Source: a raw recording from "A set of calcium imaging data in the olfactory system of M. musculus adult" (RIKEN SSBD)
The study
In vivo two-photon GCaMP imaging (Olympus FV1000) in the adult mouse olfactory system, covering sensory neuron cell bodies, their axon terminals in glomeruli, and mitral/tufted cell dendrites and cell bodies. The collection compares activity during nasal airflow (natural breathing, artificial sniffing or continuous flow) and during odors at several dilutions.

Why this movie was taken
It is one of repeated trials at airflow rates 50, 100, 200 and 300 on field anterior3; this is rate 100 (probably mL/min), trial 1. GCaMP (variant not recorded) in mitral/tufted cell dendrites in glomeruli reports calcium. Both panels show the same 509 x 509 µm field, 1.99 µm per pixel. Left: fluorescence in gray, fixed contrast, lightly smoothed. Right: dF/F against the mean of 0-9 s, 4 µm blur: black no change, red +30%, yellow +80%, white +150% or more, blue -25%, cyan -50%. There are 104 frames, 0.429 s apart, 0.0 to 44.2 s from recording start. Airflow times were not recorded; an onset near 13 s is only an estimate from sampled trials of the series. Each frame is a 3-frame running mean, without motion or bleaching correction. Single sniffs cannot be resolved; fast flicker or banding may be aliasing.

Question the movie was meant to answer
Does calcium in mitral/tufted cell dendrites change with nasal airflow at this rate, and if so where, when and in which direction?

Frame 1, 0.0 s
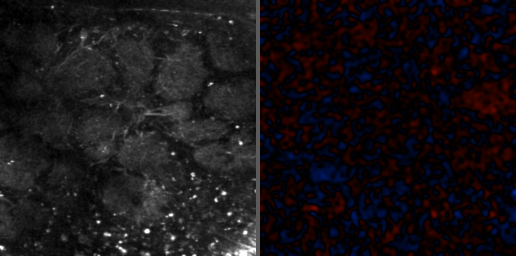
Mitral and tufted cells here hold the dendritic tufts with which they collect input from the nose. Each rounded territory in the GCaMP image, roughly 50-100 µm across, is a glomerulus, filled with fine tuft branches too thin to separate, and a few thicker processes, probably dendrites, run in the darker gaps between glomeruli. The scattered brilliant puncta are probably autofluorescent or indicator-filled debris rather than active cells.

In the mouse, sensory neurons expressing the same odorant receptor converge on each glomerulus and release glutamate onto the tufts, while local interneurons inhibit both the sensory terminals and the tufts. Many sensory neurons are also mechanosensitive: in other rodents airflow drove sensory axons in about half of all glomeruli, to differing degrees [PMC13116878]. Recruited inhibition could instead lower tuft calcium. The experiment asks which outcome each glomerulus shows at this flow rate.

The tufts are now at rest or in ongoing spontaneous activity: dF/F is mostly fine-grained noise around zero. One glomerulus at the edge of the field sits about 5% above its baseline mean and another, dimmer territory about 4% below. Because these patches are glomerulus-sized, they probably reflect small spontaneous or breathing-linked fluctuations, though a slight focus shift could do the same. Neither can yet be called an airflow response.

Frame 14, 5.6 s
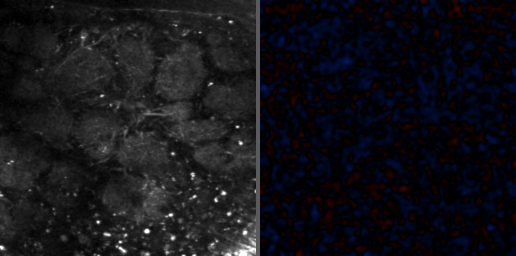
The tufts stay at their resting calcium level, with no glomerulus entering a sustained rise or fall. The two patches that stood out at the start had faded by 0.9 s, so they were at most brief fluctuations in tuft activity. That first frame was also noisier, which weakens the case that they were biological.

Between about 4.7 and 5.6 s, several glomeruli in the half of the field away from the debris-rich area dip slightly below their baseline mean, after being close to it or marginally above. Because the dip is shallow and spans neighbouring glomeruli and the gaps between them, it does not look like one receptor channel losing its input. A shared change in breathing-linked drive or inhibition could cause it, but so could slight tissue movement or slow bleaching.

This sets the range of resting variation: an airflow response will have to be larger, longer-lasting or more clearly confined to particular glomeruli.

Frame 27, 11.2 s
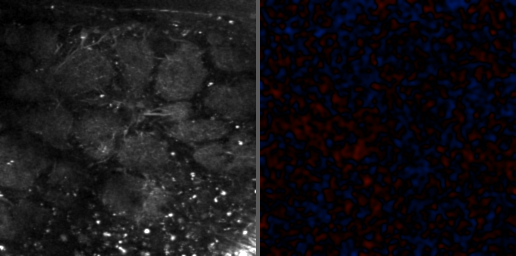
The mitral and tufted cell tufts remain in their resting range, with no glomerulus leaving baseline by a clear margin. The shallow shared dip at 5.6 s had largely gone by 6.4 s, which argues against bleaching and favours a passing change in breathing-linked drive or slight tissue movement.

The one hint of structure comes late. At 10.3 s, two or three neighbouring glomeruli on the side away from the main dendrite bundle, and another near the opposite edge, sit slightly above baseline. By 11.2 s the edge patch has mostly faded, while the neighbouring group stays weakly raised. These tufts may be receiving a little more sensory input, but the rise is well under 30% and no larger than earlier flicker. Because the patches at 10.3 s lie in roughly the same scan band, breathing sampled at different phases as the laser crosses the field could also produce them.

This is therefore not yet an airflow response; persistence and growth in the same glomeruli would be needed.

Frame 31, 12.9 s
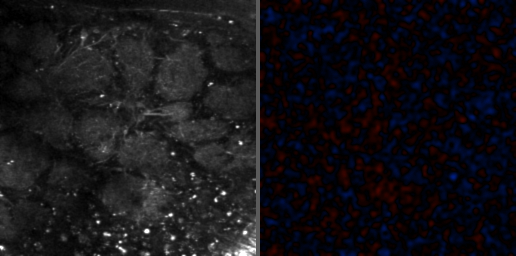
The mitral and tufted cell tufts are still at resting calcium as the estimated airflow onset approaches, and no glomerulus has begun a clear rise or fall. The weakly raised group seen at 11.2 s lost its coherence by about 12.0 s, so it was probably a passing fluctuation in tuft input rather than the start of a response.

The glomerulus bordering the debris-rich area now sits 1-2% above baseline, with hints from about 12.0 s, while tufts near the opposite edge of the field are marginally low. Both deviations are within the earlier flicker, and the running average makes neighbouring frames look more consistent than they are. The tissue holds its lateral position to about 0.1 µm, so sideways movement is not hiding or imitating a response; one debris punctum dims gradually by about 10%, which suggests local bleaching or a slight focus change and carries no neuronal signal.

If air is already flowing, it has not yet produced a detectable change in tuft calcium.

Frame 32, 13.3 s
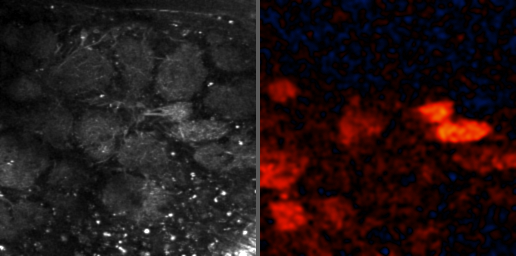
Mitral and tufted cells in selected glomeruli have abruptly raised their tuft calcium, the first change well beyond resting flicker and close to the estimated airflow onset. Two adjoining glomeruli at the thick dendrite bundle lead at roughly 40% above baseline. Three on the opposite edge reach about 15-20%, one near the centre about 12%, and other tufts rise only faintly. The tissue has not shifted, so this is not movement, and the same glomeruli begin to rise in the same frame in repeat trials of this field, as a timed stimulus would produce.

Sensory axons are probably releasing glutamate onto these tufts, recruiting calcium entry through NMDA receptors and voltage-gated channels. Different receptor channels probably differ in airflow sensitivity, while local inhibition could restrain the weaker ones. Trace odor in the air is another possible source.

The glomeruli scanned earliest remain flat, including the one beside the leading pair, but cannot yet be called unresponsive: the laser probably passed them before the rise began. Frame averaging probably also understates the first jump.

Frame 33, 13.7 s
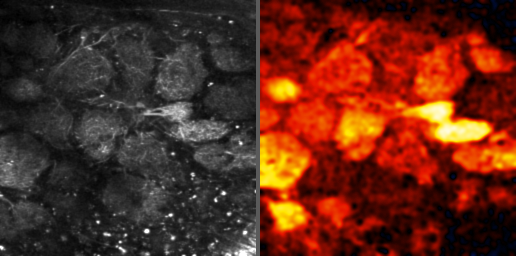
Airflow-linked excitation has now spread to mitral and tufted cell tufts in most glomeruli, but its strength differs sharply between them. The leading pair reaches roughly 120% above baseline, the edge group and the central glomerulus about 55-70%, and many others only 30-40%. The early-scanned glomeruli that were flat at 13.3 s have joined, which supports the idea that the laser passed them before the rise began, so their lag need not be a biological delay.

The glomerulus beside the leading pair rises only to about 12%, and another between two moderately active ones to about 20%. Such neighbours probably receive less airflow-sensitive input or stronger local inhibition. No glomerulus falls clearly below baseline.

The thick dendrites entering the leading glomerulus also brighten, to about 80%, so calcium rises beyond the tuft, probably through voltage-gated channels opened by spikes. The leading pair triples its signal, more than the doubling that averaging a single step would give, so its calcium is still growing.

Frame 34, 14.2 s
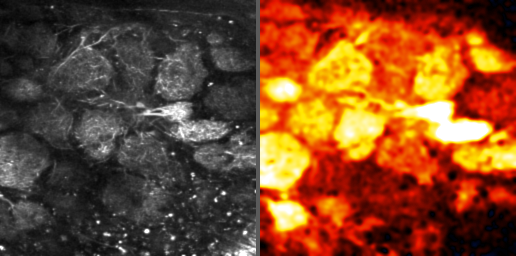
Mitral and tufted cells are still gaining tuft calcium across most of the field, and the ranking between glomeruli is largely preserved. The leading pair is now at or beyond the 150% display limit, so its further growth is hidden. The three edge glomeruli and the central glomerulus reach roughly 100-120%, and many moderate glomeruli about 70-80%, at least double their level at 13.7 s. Sustained sensory glutamate release and spiking probably add calcium faster than the cells clear it, although slow GCaMP kinetics and frame averaging also stretch the rise.

The glomerulus beside the leading pair now rises to nearly 30%. Its tufts are therefore weakly driven or strongly restrained rather than silent, unless out-of-focus light from active neighbours contributes.

The thick dendrites entering the leading glomerulus brighten further, consistent with spike-driven calcium entry. The debris-rich corner stays below 10%, arguing against a uniform brightness change. No glomerulus shows suppression.

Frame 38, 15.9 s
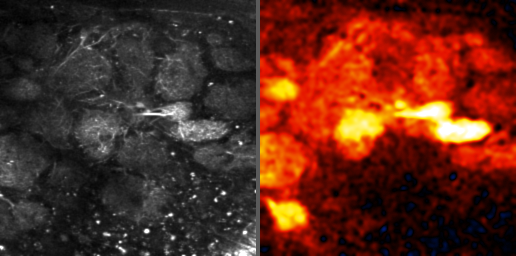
Airflow-linked excitation peaked around 14.6 s, and most mitral and tufted cell tufts are now losing calcium, at glomerulus-specific rates. Moderately active glomeruli fall from roughly 100% above baseline at the peak to about 30-40%, and the weakly active one below the leading pair is nearly back to rest at 10%. The leading pair and its thick dendrites remain strongly raised, though now dropping below the display limit in places.

The central glomerulus and the largest edge glomerulus peaked similarly, yet the first holds near 80% while the second drops to about 45-50%. Uniform calcium clearance or GCaMP decay would not easily explain this, so some tufts are probably still driven. In trials of this field at higher flow, tufts stay raised for about 10 s from the same onset, so air is probably still flowing here. Sensory adaptation or GABA-mediated inhibition of sensory terminals and tufts may therefore be cutting input unequally.

The weak glomerulus beside the leading pair peaked near 35% and has fallen to about 23%, a smaller relative loss than its moderate neighbours show.

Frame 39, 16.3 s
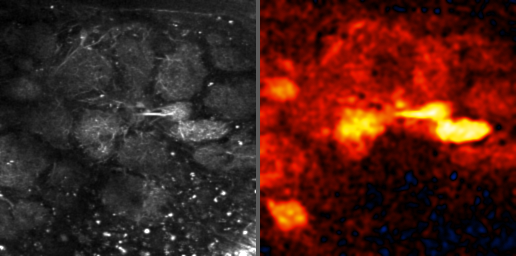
Mitral and tufted cells are now losing tuft calcium in every clearly active glomerulus, so the shared drive has probably weakened across the field. The small edge glomeruli fall from roughly 70% above baseline to about 46%, the largest edge glomerulus to about 25%, and many moderate tufts to about 20%. The leading pair and its thick dendrites drop clearly below the display limit, to near 90-110%, so spike-driven calcium entry is probably easing there too.

A loss of about a third in 0.4 s is plausible for calcium clearance and GCaMP decay once input falls. The central glomerulus loses a little less, from about 80% to 56%, and the leading pair about a quarter, consistent with residual input to the tufts driven hardest. The weak glomerulus beside the leading pair also slips, to 20%.

Negative specks have increased slightly in the debris-rich area but still outline no glomerulus. Because tufts in this field remain raised for several more seconds when the flow is higher, adaptation or inhibition probably explains the decline better than the end of airflow.

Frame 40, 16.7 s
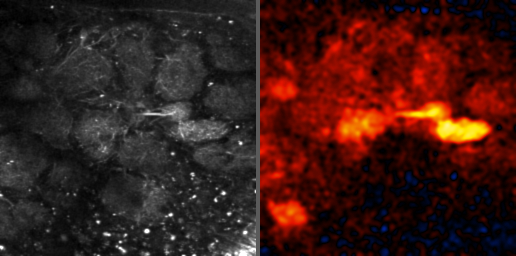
Mitral and tufted cells continue to lose tuft calcium, and most of the active glomeruli now decline at a similar proportional rate. The central glomerulus falls from about 56% above baseline to 37%, while the two small edge glomeruli drop from about 46% to 30-33%. These losses are all close to a third, so no special clearance is needed for the central glomerulus; its input probably just weakened later.

The leading pair retains the strongest signal, but its members are separating. The glomerulus without the thick dendrites is still near 85%, having lost only about a fifth, while the other member and its thick dendrites drop by a third to about 60%. The smaller loss in the first suggests some continuing sensory drive, although high calcium that partly saturates GCaMP could also slow the visible decay.

Many moderate tufts remain weakly raised at about 15-20%. Negative specks are somewhat more numerous in the debris-rich area but still form no glomerulus, so inhibition below rest is not shown.

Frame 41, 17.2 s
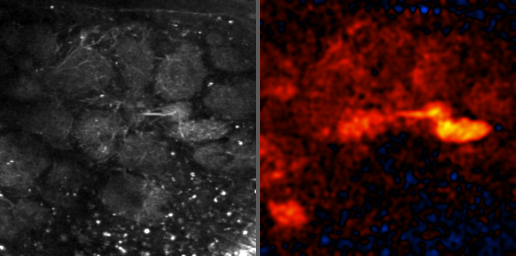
Mitral and tufted cells keep clearing calcium from their tufts, and glomeruli that fell together now separate by how much they retain. The central glomerulus drops from about 37% above baseline to 22%. Of the two small edge glomeruli, one fades to about 18%, while the one nearer the debris-rich area keeps about 26%. The brighter leading glomerulus still holds about 60%, and its partner and thick dendrites dim to about 40-45%, so any remaining sensory drive there is also weakening.

Thin processes, probably dendrites, across a moderate glomerulus now stand out at about 25% as the surrounding tuft sinks toward 15%. Their calcium may clear more slowly or they may belong to cells still firing, but slight movement of such thin structures could mimic this.

Negative specks now reach the weakly active glomerulus below the thick dendrites. They are patchy and that glomerulus is still marginally above baseline on average, so neither an undershoot nor inhibition is established there.

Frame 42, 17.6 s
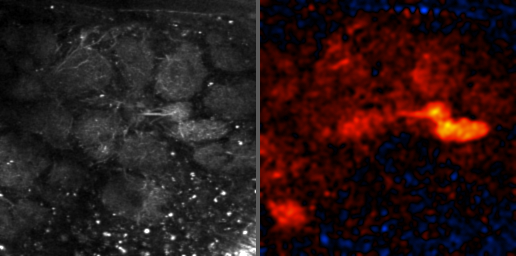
Mitral and tufted cells are still clearing tuft calcium, and the losses are now slower in absolute terms, as expected when decay approaches rest. The central glomerulus drops from about 22% above baseline to 16%. The brighter leading glomerulus slips to roughly 53%, while its partner barely changes, near 43%, and their thick dendrites dim to 30%. Spike-driven entry there is probably still easing.

The small edge glomerulus nearer the debris-rich area holds just above 20%, while the other fades to about 10%, so the first may keep some sensory input. The weak glomerulus beside the leading pair falls to about 8%, evenly across its tuft and close to the formerly moderate glomeruli, so it shows no sign of a sustained drive of its own.

One thin dendrite-like process stays near 30% as the tuft around it fades, which slight movement could still mimic. Shallow negative patches persist below the thick dendrites and newly appear in a dim corner outside clear glomeruli, weakening the case for glomerulus-specific inhibition.

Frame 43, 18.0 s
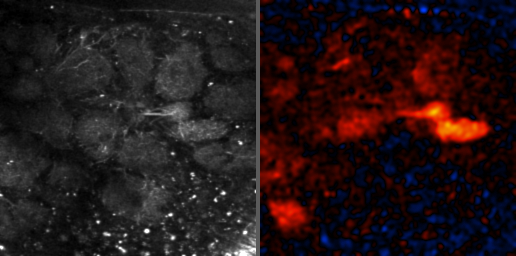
Mitral and tufted cells in most moderate glomeruli are now within about 10% of resting calcium, so the airflow response is narrowing to the few tufts that were driven hardest or are losing calcium most slowly. Small negative gaps appear among the tufts between the central glomerulus and the thin dendrites. By contrast, the leading pair loses little, staying near 40-50%, and the small edge glomerulus beside the debris-rich area holds near 20%. These plateaus favour some continuing sensory input over pure clearance, although neighbouring averaged frames share data.

The thin dendrite-like process still holds about 30% while its surrounding tuft has sunk to 7%. A dark spot now lies alongside it and the tissue has begun to drift, by about 0.3 µm since baseline, so persistent firing there remains unproven.

The shallow negative patch below the thick dendrites persists in the weakly active glomerulus, which on average is back at baseline. Inhibition or an undershoot is possible, but similar specks spread through the debris-rich area, so a small focus change or bleaching could also explain it.

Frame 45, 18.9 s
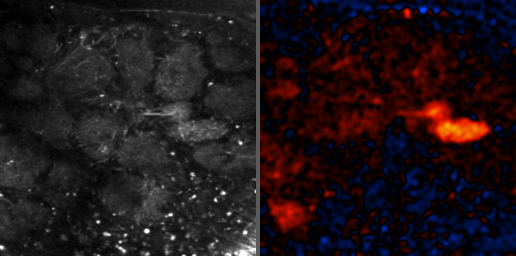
Mitral and tufted cells of the leading pair now clearly differ in how they hold calcium. The glomerulus without the thick dendrites stays near 50% above baseline, while its partner drops from about 40% to 30% and the thick dendrites dim to about 20%. Spiking in the partner's cells has probably eased, whereas the first glomerulus may still receive sensory input. The small edge glomerulus beside the debris-rich area starts to slip, to about 16%.

The central glomerulus falls to about 6%, merging with the other tufts. The weak glomerulus beside the leading pair is close to rest, at about 4%. The thin dendrite-like process fades too, to below 20%, which makes persistent firing there less likely.

The shallow negative patch below the thick dendrites is more continuous and may reflect local inhibition or an undershoot. It averages only about 2% below baseline, and the debris-rich area is equally low, so a focus change or bleaching remains possible.

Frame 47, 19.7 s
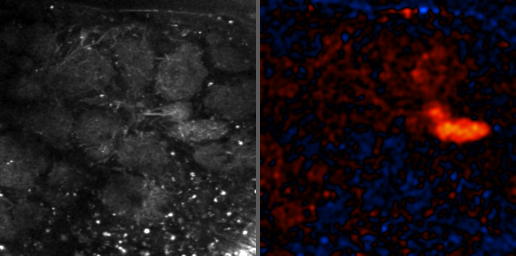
Mitral and tufted cells are now holding clearly raised calcium almost only in the leading pair, while the rest of the airflow response fades into resting variation. The glomerulus without the thick dendrites falls only slightly, to about 44% above baseline. Its partner drops to about 23% and the thick dendrites to near 9%, so spike-driven entry there has probably eased further. Continuing sensory input could sustain the slower tuft, although slower clearance or GCaMP unbinding remains possible.

The small edge glomerulus beside the debris-rich area falls from about 16% to 6%, passing through 10% at 19.3 s, so little of its earlier plateau is left. The other edge tufts are within about 5% of rest, and the central glomerulus has reached baseline.

Shallow negative patches now extend toward the lower border of the central glomerulus. Delayed inhibition or an undershoot could lower tuft calcium, but the patches cross glomerular borders, reach the debris-rich area and average only about 2%, so bleaching or a small focus change remains at least as likely.

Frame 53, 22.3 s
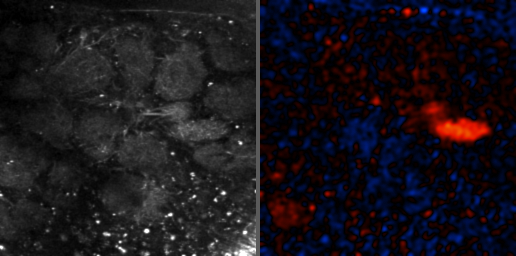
Mitral and tufted cells in the leading glomerulus without the thick dendrites probably still receive sensory input of fluctuating strength. Their tuft calcium stops falling, climbs modestly from about 44% to 53% above baseline by 21.5 s, then drops to about 35%. Slow clearance or GCaMP unbinding alone would not produce a rebound. Its partner stays flat near 20% until 21.5 s and then sinks to about 13%, so the bump is not a shared brightness change, although frame averaging could stretch one bright frame or a sampled breath into it.

The small edge glomerulus beside the debris-rich area stays near 5-10%, so its decline has nearly stopped rather than ended in full recovery. The other tufts settle around rest.

The central glomerulus, strongly excited earlier, now lies about 6% below baseline. Delayed inhibition or an undershoot after activity is more plausible now that the patch roughly fits one glomerulus and is deeper than the 2-3% seen in the debris-rich area, but a focus shift or bleaching remains possible.

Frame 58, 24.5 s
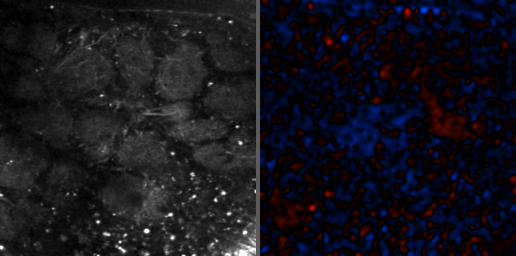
Mitral and tufted cells in the leading glomerulus without the thick dendrites have lost the input that was probably sustaining them. Their tuft calcium fluctuates between about 30% and 40% above baseline until 23.6 s, then drops to roughly 22% and 5% in the next two frames. That final fall is proportionally faster than the decay after the main peak, so slow clearance or GCaMP unbinding cannot easily explain the long plateau; continuing sensory drive is now the better reading.

The small edge glomerulus beside the debris-rich area holds near 9% until 24.0 s, then falls to about 4%. Near-simultaneous loss in two distant glomeruli suggests a shared cause. In repeat trials at this and higher flow rates, whichever tufts are still raised collapse in these same frames, so airflow probably stops at about 23-24 s, roughly 10 s after it began. The leading partner, already low, sinks close to rest.

The central glomerulus stays about 6% below baseline. Its deficit predates this drop, so it is not an offset response; lingering inhibition remains possible, but so does a focus change.

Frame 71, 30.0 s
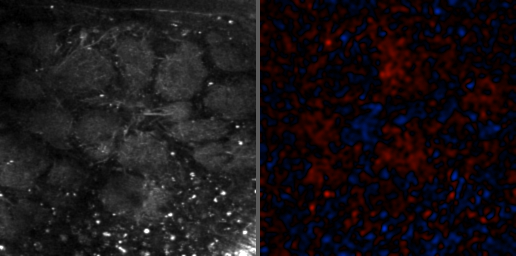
Mitral and tufted cells driven by airflow have finished recovering, and other tufts are now gaining calcium weakly and one glomerulus at a time. The last leading glomerulus reaches baseline by about 25 s. Meanwhile, one glomerulus on the side away from the debris-rich area and a small, dim one on the opposite side rise to about 4-7% above baseline from 25.3 s and stay raised. The weakly active glomerulus below the thick dendrites joins from 28.3 s at about 5%, followed by fainter rises elsewhere.

These staggered rises outlast earlier flicker. They are small, but largely the same glomeruli rise in the same period in repeat trials of this field, so they are probably locked to the end of the stimulus rather than spontaneous. Release from inhibition or the return of breathing-driven input could produce them.

The central glomerulus remains below baseline, although its deficit shrinks from about 7% to 3%. Neighbouring tufts rising past rest, including one that earlier carried negative patches, makes simple bleaching less likely as the cause of the deficits. Lingering inhibition fits better; lateral position is stable over this period, but a slow focus change is not excluded.

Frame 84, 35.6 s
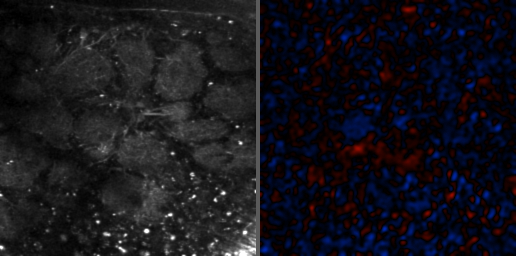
Mitral and tufted cells in most glomeruli lose their weak late calcium gains, so those rises were transient. They are most widespread around 30-31 s, then fade to 2-3% by 32.6 s, including the glomerulus away from the debris-rich area. A shared fluctuation in breathing-linked drive or network inhibition could do this, though slight focus drift could too. The glomerulus below the thick dendrites stays about 4-5% above baseline until about 34.5 s, then becomes weaker and patchier, perhaps as modest local input wanes.

The central glomerulus remains about 3-5% below baseline, and its deficit becomes more even, so the shrinkage by 30.0 s was not a lasting recovery. Prolonged inhibition or reduced spontaneous input could hold these tufts down, but about 20 s after the response, focus drift or bleaching needs serious weight. A small rise of about 15% at its lower border by 35.6 s overlaps bright structures that movement would readily affect, and faint deficits now spread to other glomeruli.

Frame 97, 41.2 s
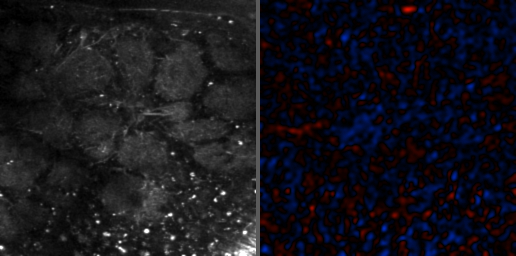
Mitral and tufted cell tufts are essentially at rest, with no renewed airflow response. The glomerulus below the thick dendrites and the bright structures at the central glomerulus's lower border lose their remaining rise nearly together by about 36.5 s. This supports a brief local fluctuation or slight movement rather than sustained drive. A faint rise of 2-3% in one glomerulus away from the debris-rich area near 39-39.5 s is equally short.

The central glomerulus stays about 4-5% below baseline, but its deficit is patchier and by 41.2 s extends beyond its border. Ongoing inhibition confined to one receptor channel is now less convincing; focus drift or bleaching could explain this, although reduced spontaneous input remains possible.

By 40.3 s, a narrow strip reaching in from the field edge rises by about 5-10% and persists to 41.2 s. It fits a thin process better than a whole tuft, perhaps a dendrite firing briefly or shifting into focus. Frame averaging could spread one brief event over this time, so it is not a glomerular response.

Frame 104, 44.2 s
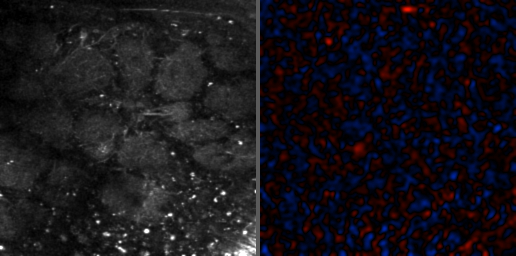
Mitral and tufted cell tufts end the recording near rest, with only weak local fluctuations. The thin process at the field edge loses its rise by about 42 s, so it was brief. One glomerulus away from the debris-rich area rises by about 3% at 42.9 s and is fading by 44.2 s, like the earlier transient gains.

The bright structures at the central glomerulus's lower border rise again from 43.3 s, to about 15%. A local dendrite or cell may be firing, but the same spot rose at 35.6 s and small movement would readily affect it. The central glomerulus's deficit has largely shrunk, to about 2%. Bleaching would not reverse, so it is now a poor explanation; reduced input, lingering inhibition or focus drift remain.

Overall, this trial shows one strong, glomerulus-specific excitation near the estimated airflow onset, long-lasting in only a few tufts, and no secure suppression. Airflow times were not recorded, but the excitation begins, and its sustained part ends, at the same times in repeat trials at this rate, so a timed stimulus such as airflow is very probably the cause.

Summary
Mitral and tufted cells collect sensory neuron input through dendritic tufts, each glomerulus pooling one receptor channel. Until 12.9 s their GCaMP signal stayed in resting flicker. At 13.3 s calcium rose abruptly in two adjoining glomeruli and several others, and by 13.7 s in most of the field; the glomeruli that seemed later were probably just scanned earlier in that frame. It peaked around 14.6 s: the leading pair reached at least 150% above baseline, many others 60-110%, and one neighbour of the pair only about 35%. Probably glutamate from airflow-sensitive axons depolarised the tufts, and spikes carried calcium into the thick dendrites.

After the peak, calcium fell at glomerulus-specific rates, as input weakened and cells cleared calcium. Most tufts were near rest by 18-20 s. One leading glomerulus held about 30-55% until 23.6 s, then reached baseline by about 25 s. The central glomerulus went from strong excitation to about 6% below baseline. Weak, staggered rises of 4-7% followed at 25-34 s, and the field ended near rest.

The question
Tuft calcium clearly changes, and the direction is upward: a widespread, strongly graded excitation starts at 13.3 s (13.7-15.0 s show it best) and has mostly decayed by 19.7 s. It is strongest in the leading pair, then in the central and edge glomeruli. The 17.2 and 22.3 s frames show the narrowing to a few tufts. No glomerulus is securely suppressed; the central deficit is shallow and follows excitation.

Stimulus times were not recorded, but five other trials of this field start in the same frame, and tufts still raised at rates 100-300 collapse together at about 23.6-24.5 s. This fits airflow lasting about 10 s, with most tufts adapting while it continues, and makes the link to a timed stimulus strong. In the single trials viewed at other rates, higher flow mainly kept more glomeruli raised until the end, and at rate 50 the plateau was absent. The movie cannot separate pressure from trace odor.

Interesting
1. One leading glomerulus outlasted its equally strong partner, fluctuated near 21.5 s, then dropped quickly after 23.6 s. Its sensory axons may adapt slowly, with the drop marking airflow offset. The time course recurs in both repeats at this rate; offset as the cause of the drop is likely, slow axonal adaptation only possible. Test: record airflow and breathing, vary duration, and image axon terminals.

2. After the drop, a few glomeruli rose weakly at 25-34 s, and largely the same ones did so in repeat trials, while the central glomerulus stayed 3-7% low for about 20 s. Release from inhibition could explain the rises, and lingering inhibition the deficit. Confidence is moderate that the rises follow the stimulus, but low for the deficit, which was smaller and briefer in repeats at this rate; focus drift remains possible. Test: repeat trials with a calcium-insensitive reference label, then block GABA receptors locally.

3. A glomerulus touching the leading pair responded only weakly. Its receptor channel may be less airflow-sensitive, or local interneurons may restrain it. The contrast recurs across trials; the mechanism is open. Test: compare terminal and tuft calcium across all flow rates using filtered air, with and without GABA block.

